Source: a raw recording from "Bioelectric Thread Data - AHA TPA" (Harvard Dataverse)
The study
Fibrin threads seeded with human iPSC-derived cardiomyocytes (WTC-GCaMP6f line) are made to carry excitation between pieces of heart tissue. Here they are stitched as sutures into a healthy, Langendorff-perfused rat heart to test delivery.

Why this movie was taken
It is one of several trials on one heart that received three sutures in turn; this one has suture 3 and 0.5 Hz pacing. The view is the left ventricle. Left: raw fluorescence (inferred green camera). Right: dF/F, 0-10%, square-root scale, black-purple-orange-pale yellow, against a running 4 s baseline, lightly smoothed and damped in dim areas. The channel mixes GCaMP6f calcium (human cells only) with a weak di-4-ANEPPS voltage signal from the rat heart (1-2%, brightening on depolarisation). Stimuli from the trigger: 8 pulses, first at 0.53 s, then every 2.000 s; a pulse does not imply a response. Electrode site not recorded (probably the suture); contraction blocker use not recorded. Whole recording, 0-16.38 s, 30 ms frames averaged from 1 ms; about half the file's 546 frames are distinct. About 33 µm per pixel before 3x enlargement. Motion is uncorrected: edge flicker may be movement, glow beside tissue scattered light.

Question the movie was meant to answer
Does fluorescence change during the recording, where, and with what timing relative to the pulses?

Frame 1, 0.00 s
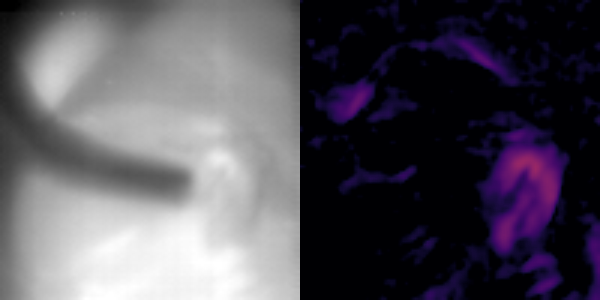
A rat left ventricle, kept alive by Langendorff perfusion, carries a sutured fibrin thread seeded with human iPSC-derived cardiomyocytes. In a working human cell, depolarisation opens L-type calcium channels, the sarcoplasmic reticulum releases more calcium, and GCaMP6f brightens, then dims over hundreds of milliseconds as calcium is pumped away. The rat myocardium has no GCaMP; its di-4-ANEPPS adds only a weak, brief voltage signal. Pacing every 2 s asks whether the grafted cells are alive and excitable after stitching, and whether they follow each pulse. Fluorescence in the graft alone would not show that they are coupled to the host.

The first recorded pulse is still 0.53 s away, yet a compact, arched patch beside the tip of the dark rod (possibly the electrode or its holder) already sits above its baseline, while most of the ventricular surface is quiet. The patch overlies a bright, folded structure in the raw view, probably the suture, so raised calcium in human cells is a reasonable guess. That would mean spontaneous firing or a response to something before the recording. The beating heart shifting a bright fold could also contribute, as the thin streaks along other tissue edges suggest. One frame cannot separate these; timing and repetition at the same site will.

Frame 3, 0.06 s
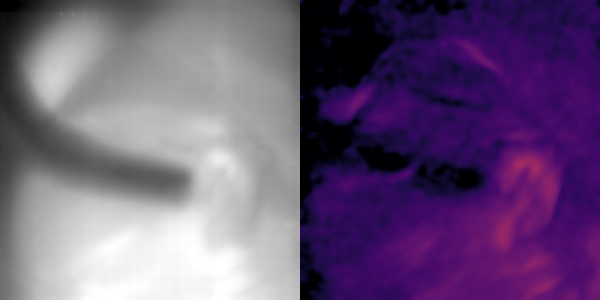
The rat ventricle has probably just fired an action potential of its own. Within about 30 ms, almost the whole exposed myocardium goes from near baseline to a weak, broad brightening, as expected when sodium channels open and di-4-ANEPPS reports the upstroke. Ventricular muscle typically conducts at around 0.5 m/s or faster, so a wave would cross this view, at most about 10 mm wide, within about 20 ms. That is too fast for these frames to show an origin or direction, and the faint flecks at 0.03 s are too close to flicker to call early activation.

The first recorded pulse is still 0.47 s away, so that pulse cannot be the cause; an intrinsic beat is likely. The rod brightens by only about a third as much as the muscle, in proportion to its own light. A lamp flicker would brighten both by the same fraction, so it is unlikely; the rod's small rise is probably scattered light.

The arched patch was already raised and brightens only slightly, perhaps from host signal underneath. Nothing here shows that the beat triggered calcium release in human cells.

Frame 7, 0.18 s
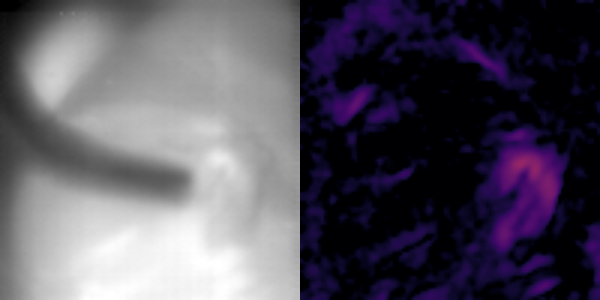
The rat myocardium has already repolarised. The broad brightening is nearly gone by 0.09 s, with only a faint remainder toward the upper ventricular surface, and most of the muscle stays near baseline through 0.18 s. Rat ventricle is known for very brief action potentials, because a strong transient outward potassium current ends the upstroke early, so a di-4-ANEPPS signal confined to about one 30 ms frame is plausible. It is also short enough that a lamp flicker remains possible; a beat should recur with the same time course.

The arched patch outlasts this event. It loses the small extra brightness, as expected if host signal had been added on top, then changes little for 90 ms. Such persistence suits the slow calcium removal of human iPSC-derived cardiomyocytes better than rat voltage. However, the tissue-edge streaks persist too, so a fold displaced from its average position could contribute. A clear decay would favour calcium; none is established yet.

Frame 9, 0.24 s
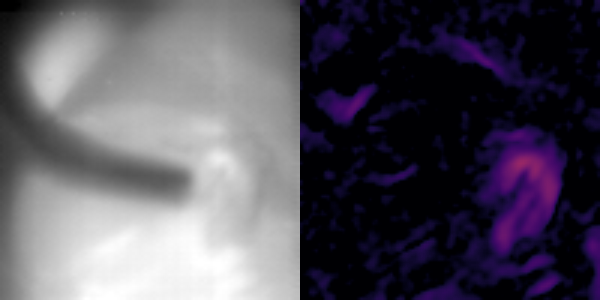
The rat myocardium stays electrically quiet: most of the ventricular surface remains near baseline, and the faint remainder toward its upper part thins further. The first recorded pulse is still 0.29 s away, so this is an unstimulated interval, with no second host beat visible.

The arched patch beside the rod tip keeps its outline and nearly its full brightness. If human cells produce it, their cytosolic calcium is still high, held up by continued entry during a long action potential or by slow reuptake into the sarcoplasmic reticulum. Immature iPSC-derived cardiomyocytes are known for slow reuptake, but about 0.24 s without clear decay also fits a lasting displacement of the bright fold.

Meanwhile, weak signals along tissue and rod edges change shape, possibly as muscle relaxes after the probable beat. The patch does not change with them, which argues only slightly against motion, since neighbouring regions can move differently.

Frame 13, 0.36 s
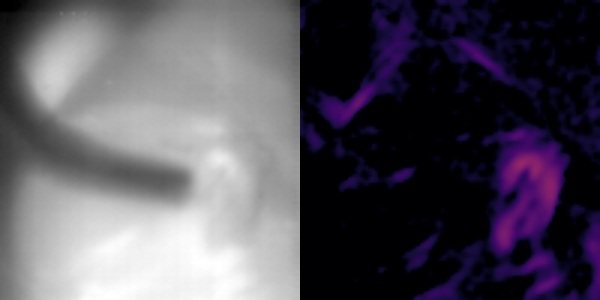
The rat ventricle remains in its quiet interval between beats: the muscle surface shows no second broad brightening, and the first recorded pulse is still 0.17 s away. Meanwhile, a weak signal lengthens gradually along the margin of the bright tissue lobe near the rod's bend, over about 100 ms. An action potential would be expected to spread across the muscle within one or two frames, so slow shifting of the tissue, perhaps as the ventricle relaxes or refills, is the better explanation.

The arched patch loses some of its dim fringe on the side facing the rod, while its core keeps nearly the same brightness. Falling cytosolic calcium should dim the core too if the cells recover together, so this is not yet a convincing decay. A plateau this long is still possible for human iPSC-derived cardiomyocytes, whose calcium transients often last more than half a second. However, the drifting margin elsewhere keeps displacement of the bright fold a serious alternative.

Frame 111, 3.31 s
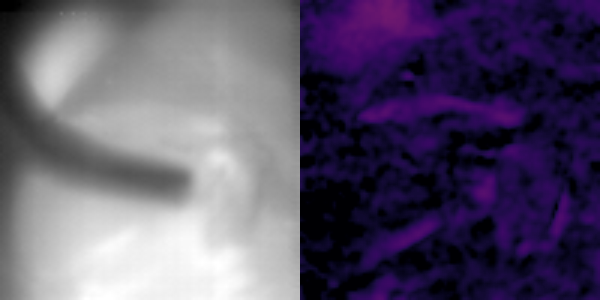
The rat ventricle has answered both pulses. Left alone, it fires about every 0.34 s, but each pulse brings a beat early. The first pulse comes about 0.14 s after the spontaneous beat at 0.39 s, and the muscle begins to depolarise in the same 30 ms frame, brightening broadly at 0.54 s. The second pulse comes only about 0.07 s after the 2.46 s beat, and a second rise follows, peaking at 2.56 s. Rat ventricle can be excited again after about 35 ms (PMC4848716), so this is possible.

After each paced beat, the heart waits 0.45 s before firing again, at 0.99 and 3.01 s. A stimulus artefact would not delay the next heartbeat. The pulses have therefore probably captured the muscle, and the extra beat has travelled back and reset the natural pacemaker. Another early beat, at 2.13 s, has no pulse and is probably an extrasystole.

The arched patch fades slowly over about 2 s, then drops between about 2.1 and 2.6 s as the tissue visibly shifts and the lobe by the rod's bend brightens. Displacement explains this better than one calcium transient. No strong, lasting calcium rise follows either pulse: the fold mostly flashes with the host beats and dims afterward, probably as contraction pulls it.

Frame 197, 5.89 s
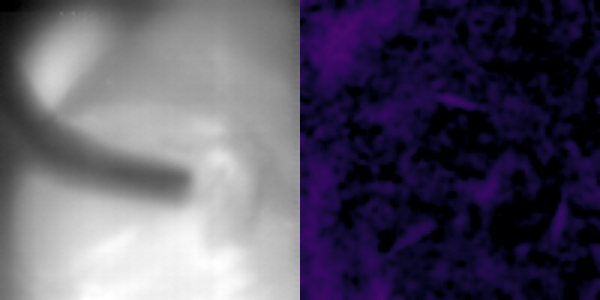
The rat ventricle has followed the third pulse, then returned to its own rhythm. The pulse falls 0.17 s after the spontaneous beat at 4.36 s, and the muscle depolarises again in the same frame, at 4.54 s. The next beat is delayed by 0.45 s, to 4.99 s, as after the first two pulses. Spontaneous beats then return about every 0.33 s, at 5.32 and 5.65 s. Capture that resets the natural pacemaker fits this pattern better than chance or a stimulus artefact.

The 5.65 s beat also shows excitation leading to movement. Its broad signal mostly fades by 5.71 s. The fold then darkens, most clearly at 5.83 s, while streaks along its edges strengthen; by 5.89 s this is easing. That electrical-then-mechanical order fits excitation-contraction coupling. The arc along the fold's outer rim at 5.62 s precedes the beat while lower muscle darkens, so it is probably tissue shifting as the ventricle fills rather than early activation.

The human cells give no detectable response to the third pulse. The fold brightens only with the host beat, falls almost to baseline within about 60 ms, and stays low until the next beat. A calcium transient would be expected to outlast the rat action potential by hundreds of milliseconds.

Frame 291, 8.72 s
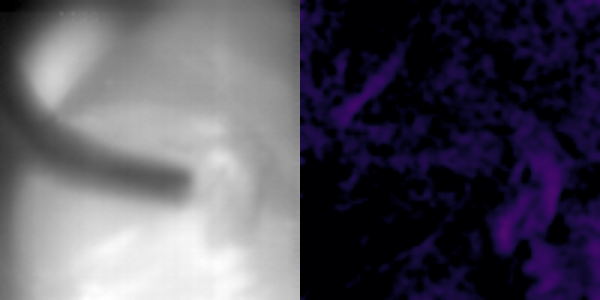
The rat ventricle has followed the fourth and fifth pulses too, so capture is consistent. The fourth comes about 0.2 s after a spontaneous beat at 6.34 s. Lower muscle begins to brighten in the pulse's own frame, the whole view follows at 6.55 s, and the next beat waits until 7.00 s. Beats then return about every 0.33-0.36 s, to 8.36 s. The fifth pulse, at 8.53 s, brings another beat in its own frame, 8.54 s, before the upper muscle is fully bright at 8.57 s. Lower muscle also leads in some spontaneous beats, so this order does not locate the electrode.

The repeated resetting points to true excitation rather than artefact. Rat ventricle recovers quickly enough to accept a beat this early.

The fold brightens faintly at 8.66 s and clearly by 8.72 s, after the host signal has faded. A delayed calcium rise in human cells would fit this one event, but the fold stayed near baseline at the same delay after the fourth pulse. Lower muscle also darkens as the fold brightens. A change in how this early beat pulls the tissue is therefore more likely than a graft response to the pulse.

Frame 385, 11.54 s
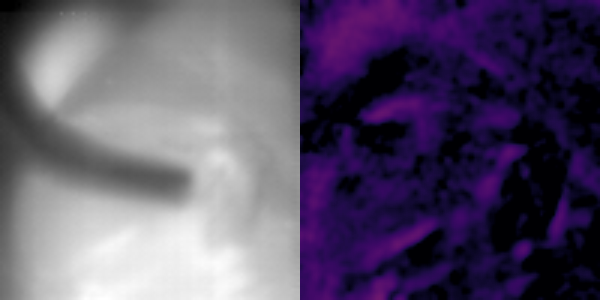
The rat ventricle follows the sixth pulse as it followed the others. After the fifth pulse the heart waited until 8.99 s, then beat about every 0.33 s to 10.34 s. The sixth pulse, about 0.2 s later, brings an early beat, bright at 10.55 s, and the next comes 0.45 s after it, at 11.00 s. By 11.33 s the spontaneous rhythm has resumed, with that beat still bright at 11.36 s and mostly repolarised by 11.42 s. The free-running rhythm is about 175-180 beats per minute.

The heart as a whole also shifts, between about 10.3 and 10.6 s. The fold has been weakly bright between beats since about 9.3 s; it now darkens, while the lobe by the rod's bend and the band above the rod brighten. The same shift occurred at about 2.1-2.6 s, 8 s earlier. It begins before the pulse, so the pulse does not cause it; perfusion or the apparatus may.

The human cells again give no visible response. The fold is darker for the whole 0.4 s after the sixth pulse apart from the host flash, and stays dark between beats through 11.54 s. Contraction deepens that darkness about 0.15 s after the 11.33 s beat.

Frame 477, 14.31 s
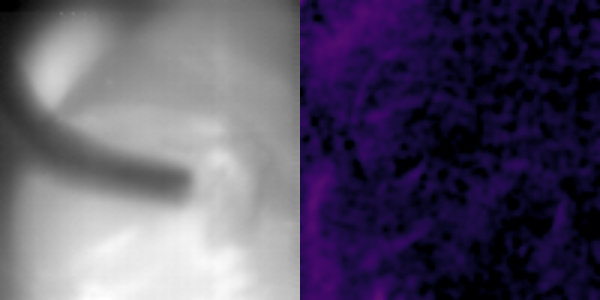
The rat ventricle has followed the seventh pulse and kept its own rhythm in between. After a spontaneous beat at 12.35 s, lower muscle starts to brighten in the pulse's frame, at 12.53 s, and the whole view follows at 12.57 s. The next beat waits 0.45 s, to 13.02 s. Spontaneous beats then return about every 0.33 s, including the one at 14.01 s, which mostly repolarises by 14.07 s.

After the paced beat, the fold's arch and lower end stay weakly bright at 12.60-12.63 s, then fade within about 0.15 s. The tissue lobe margin by the rod's bend brightens with them. The same happens after the spontaneous beat at 14.01 s: the fold's rim and lower end are weakly bright from 14.07 to 14.19 s, along with the lobe margin. A signal that follows paced and unpaced beats alike, and appears at several edges together, is most likely contraction moving the tissue.

Calcium in human cells should take longer to rise and fall than this. No such transient follows the seventh pulse, so the electrode appears to excite the host without visibly activating the graft.

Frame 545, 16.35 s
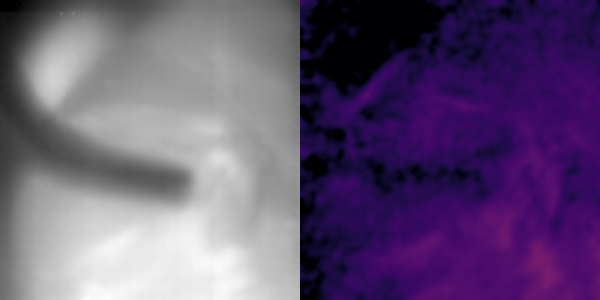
The rat ventricle has followed the eighth and last pulse, making capture complete for this recording. A spontaneous beat at 14.37 s is followed by the paced one, which begins at 14.55 s in the pulse's frame and fills the view by 14.58 s. The next comes 0.45 s after that onset, at 15.00 s. The heart then drives itself about every 0.33-0.36 s, with its last two beats at 16.02 and 16.35 s.

The fold darkens just after the paced beat, then brightens weakly from about 14.7 to 14.9 s. It also brightens before spontaneous beats, at 15.99 and 16.29 s, and is dim in between. Before those beats the lobe margin by the rod's bend rises in parallel and the lower muscle darkens, so tissue moving as the ventricle contracts and refills is the likeliest cause. Human cells driving the host is unlikely, because the fold's timing relative to the beat varies.

Overall, all eight pulses excited the rat muscle, and none produced a clear calcium transient in the graft. The electrode was therefore probably stimulating host tissue directly. That does not show that the human cells were dead: too little current may have reached them, or they may not have responded at this site.

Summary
The rat ventricle fires its own action potentials about every 0.34 s (175-180 beats per minute), and each pulse adds an early one. Each brightens di-4-ANEPPS across the muscle for one or two 30 ms frames, as expected from rapid rat repolarisation. All eight pulses, 0.07-0.21 s after a host beat, are followed by depolarisation starting in the pulse's own frame. The next beat then comes 0.45 s later. An unpaced recording of the same heart keeps a regular 0.34 s rhythm, with no such early beats or pauses, so this is very probably true capture with resetting of the natural pacemaker. One early beat, at 2.13 s, has no pulse.

The arched patch on the fold, probably the suture, is strong from the start, fades over about 2 s and drops at 2.1-2.6 s. Its brightness between beats tracks the fold's position closely, so displacement explains it better than calcium. Contraction and refilling also change the fold with many beats. Slow shifts of the whole tissue at about 2.1-2.6 and 10.3-10.6 s brighten the lobe by the rod's bend.

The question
Yes, fluorescence changes. The rat muscle brightens broadly with every host beat, including one starting within about 30 ms of each pulse. The fold and tissue edges change mainly with movement. The fold does not show a calcium transient after the pulses: 0.12-0.39 s after each, its raw brightness is never more than about 0.25% above its level just before. In two later recordings of the same suture (020 and 021), after the electrode was moved, a patch at the rod tip brightens after every pulse by about 20% averaged over the patch, peaks about 0.31 s later and decays over roughly a second. A response of that size would be obvious here. A very weak one, below the movement, is not excluded.

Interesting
1. Here the pulses capture the host without visibly activating the graft. In the later recordings, the graft responds each time while the host keeps an almost regular rhythm. Electrode position probably decides which tissue is excited, which suggests that excitation did not readily cross between graft and host in either direction. I am confident of the contrast, less so of poor coupling. Recorded electrode sites, a stimulus-strength series and 1 ms frames would test it.

2. The gap after each paced beat is about 0.45 s, whatever its prematurity. This suggests that the beat travels back to the atria and resets the sinus node. Confidence is moderate; an atrial electrogram would show it.

3. The tissue shifts about every 8 s. The unpaced recording and both later ones show the same interval, so pacing is not the cause; a perfusion pump, drip or bath cycle is my guess. Perfusion pressure recordings would test it.

